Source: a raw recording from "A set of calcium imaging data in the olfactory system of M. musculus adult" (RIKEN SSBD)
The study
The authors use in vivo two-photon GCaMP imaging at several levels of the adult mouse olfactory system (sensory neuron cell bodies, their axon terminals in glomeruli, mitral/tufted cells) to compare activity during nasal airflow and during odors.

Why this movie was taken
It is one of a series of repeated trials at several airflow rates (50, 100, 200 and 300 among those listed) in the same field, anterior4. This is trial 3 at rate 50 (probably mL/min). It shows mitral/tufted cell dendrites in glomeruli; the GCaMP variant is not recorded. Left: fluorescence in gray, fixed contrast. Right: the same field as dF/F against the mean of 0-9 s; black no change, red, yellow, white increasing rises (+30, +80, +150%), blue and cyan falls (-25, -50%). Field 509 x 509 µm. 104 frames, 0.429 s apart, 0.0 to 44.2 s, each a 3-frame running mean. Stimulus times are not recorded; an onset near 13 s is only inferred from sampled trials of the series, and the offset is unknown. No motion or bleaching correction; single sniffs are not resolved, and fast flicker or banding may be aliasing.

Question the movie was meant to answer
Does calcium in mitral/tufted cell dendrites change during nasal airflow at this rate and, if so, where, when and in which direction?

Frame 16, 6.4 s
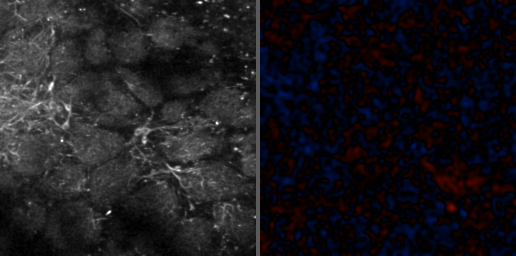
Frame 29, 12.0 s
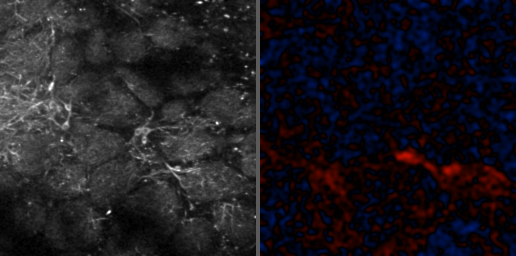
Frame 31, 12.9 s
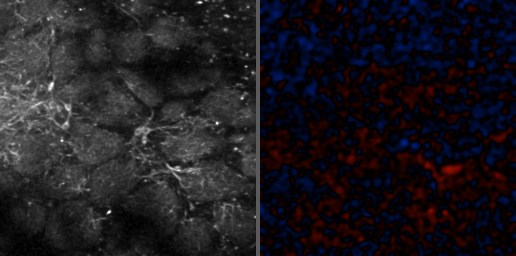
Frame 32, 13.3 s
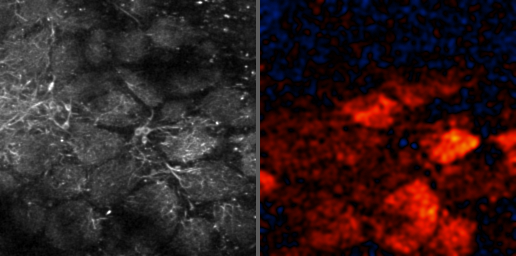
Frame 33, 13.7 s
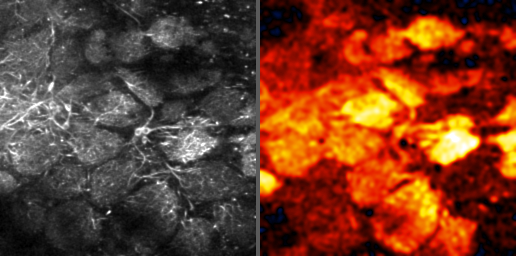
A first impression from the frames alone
A single small cell and a nearby glomerular tuft occupy mostly opposite calcium states through the trial. Seen: the small body is raised near 3.4-3.9 s, while the tuft is low or only just back at baseline. It is low near 10-11 s while the tuft is raised, raised at about 17.6-23.6 s while the tuft is suppressed, and low for most of 27.5-44.2 s while the tuft is persistently active. The exceptions are 24.0-24.9 s, when both are slightly raised, and the burst peak. The earlier notes follow each one but do not link them. Known: juxtaglomerular interneurons can inhibit tufts. Inference: the cell may restrain this tuft, be inhibited by its output, or share an opposing input with it. With only about four slow alternations, chance is possible. A slow focus change that brings one into the plane while removing the other is the main rival, and small dark spots beside the body make it a serious one.

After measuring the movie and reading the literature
Cell and tuft opposed in one trial
In this recording a small cell-sized bright body and a nearby glomerular tuft brighten and dim in opposition, but none of three repeat recordings of the same spot shows this throughout, so the match is most likely two separate after-effects of the airflow that happened to line up.

The decisive tests, identifying and silencing the cell and taking a z-stack, cannot be run on these files. The test that could be run went against a standing link: over quiet frames a body trace fits its own trial's tuft no better than another trial's (permutation p=0.79).

What is seen: a small two-lobed body below a pair of presumably tufted somata, and a tuft beyond the crossing dendrites, take opposite states in this one trial. Their correlation is -0.87, and -0.92 after the burst, beyond surrogates. It survives a bleaching correction (-0.72 and -0.87). The alternations before airflow are within chance, and the joint rise at the burst peak is not shared by the lobe farther from the somata.

Of three repeats in the same plane, none shows it over the whole trial (+0.38, 0.00, -0.03). One, 50_4, shows it after airflow (-0.78). In 50_4 the tuft fell at about 8 s, before airflow, with the body also at or below baseline, and in 50_1 both are low late.

The body has a reproducible course: a dip at 10-13 s and a peak at 17-24 s in 4 of 4 trials. Its late low is partly bleaching. The tuft's aftermath ranges from +10% to -43%. In trial 3 the two mirror each other; the body's lower lobe in 50_4 predicts trial 3's tuft almost as well as its own does (-0.83 against -0.85). Other structures oppose the tuft too.

Several measurements go the other way. In late frames same-trial pairs beat swapped ones (p=0.042, uncorrected, the minimum with four trials). High-passed traces are negative after airflow in 3 of 4 trials, with swapped pairs nearly as negative (p=0.083). Residuals stay at about -0.3 in 2 of 4. State-dependent inhibition therefore remains possible. I put coincident airflow-locked time courses at about 65%, local inhibition at 15%.

Focus change is weakened, not excluded. Adjacent somata fall slightly while the body rises, a strand about 18 px away covaries with the body in all four trials, and static puncta do not. But a small shift peaks near the body's raised phase in three trials, and depth was never measured. Running means and blur inflate significance but cannot make signs opposite.

The source paper was not readable. The nearest opened paper, PMC3578271, reports ON, OFF and inhibited juxtaglomerular neurons in vivo. 'Not real' refers to the standing link; the opposition itself is in the pixels. What remains is one body with a delayed rise after airflow, cause untested.

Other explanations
1. Local inhibition of the tuft by the cell, or of the cell by the tuft (about 15%), possibly only in some states.
For: all the 'against' items above; reciprocal periglomerular/tufted inhibition is known in slices.
Against: whole-trial link in 1 of 4 same-plane trials; r +0.39 after airflow in 50_1; in 50_4 the tuft fell at about 8 s with the body also at or below baseline; permutation p=0.79. Lag gives no usable direction. Cell identity and causation are untested.

2. Slow focus change (about 12%).
For: a lateral shift of up to 0.25 px peaks at 17-22 s in 50_3, 50_1 and 50_4, near the body's raised phase. There is no z-stack, so the decisive test cannot be run.
Against: in 50_3 partial r given lateral shift and a crude plane proxy is still -0.82; the adjacent somata change by -3 to -9% while the body rises; the body, its neighbour strand (0.63-0.82 in 4 of 4 trials) and not the static puncta (median r -0.02 to 0.18 in four trials) covary. The strand could share the body's depth, and the proxy is contaminated near the tuft.

3. A tight shared opposing input (about 8%).
For: both change after airflow.
Against: it should repeat from trial to trial, and does not.

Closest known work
Nearest: PMC3578271 (opened in passages), in vivo calcium imaging of juxtaglomerular neurons with ON, OFF and inhibited odor responses, including an activated and an inhibited cell in one field. Same: opposite signs and after-stimulus rises in small cells. Differs: odor and dye; no slow cell/tuft opposition found in the passages. Left as new: only an airflow-locked delayed rise in one body, 4 of 4 trials.

PMC8664379 (opened in passages): slices; strong reciprocal inhibition between tufted and GAD65 periglomerular cells. Same: the proposed mechanism. Differs: no in vivo slow states.

PMC6597857 (opened in passages): tufted-cell suppression by inhaled clean air and baselines that fluctuate within a trial. Differs: inhalation-locked, no cell/tuft pair.

PMC13116878 (opened in passages): awake glomerular basal activity, partly airflow-driven. Differs: maps, not a cell/tuft pair.

PMC13379368 (opened in passages): periglomerular imaging during odor and learning; no cell/tuft pairing in the passages read.

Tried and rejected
- Lateral drift alone: at most 0.25 px in 50_3, r 0.21 with the lower lobe.
- Plane-shift proxy from 100_4 and 300_3: leaves -0.82 in 50_3, contaminated near the tuft.
- Static puncta as focus and bleaching markers: median r with the body near 0; late decline 1-16%.
- Bleaching as the cause of opposition in 50_3: rejected, r -0.72 after trend correction.
- My earlier use of 50_4 late as a shared low: withdrawn, as it matches the bleaching control.
- Burst-peak joint rise: the lower lobe does not share it.
- Lag: broad minimum near -4 to 0 frames in 50_3.
- Processing: the 3-frame mean and blur lengthen autocorrelation and inflate apparent significance but cannot create opposite signs; clipping hides some of the body's rise. A single plane leaves depth unmeasured.
- Cell identity: unresolved, one bilobed cell or two small ones.

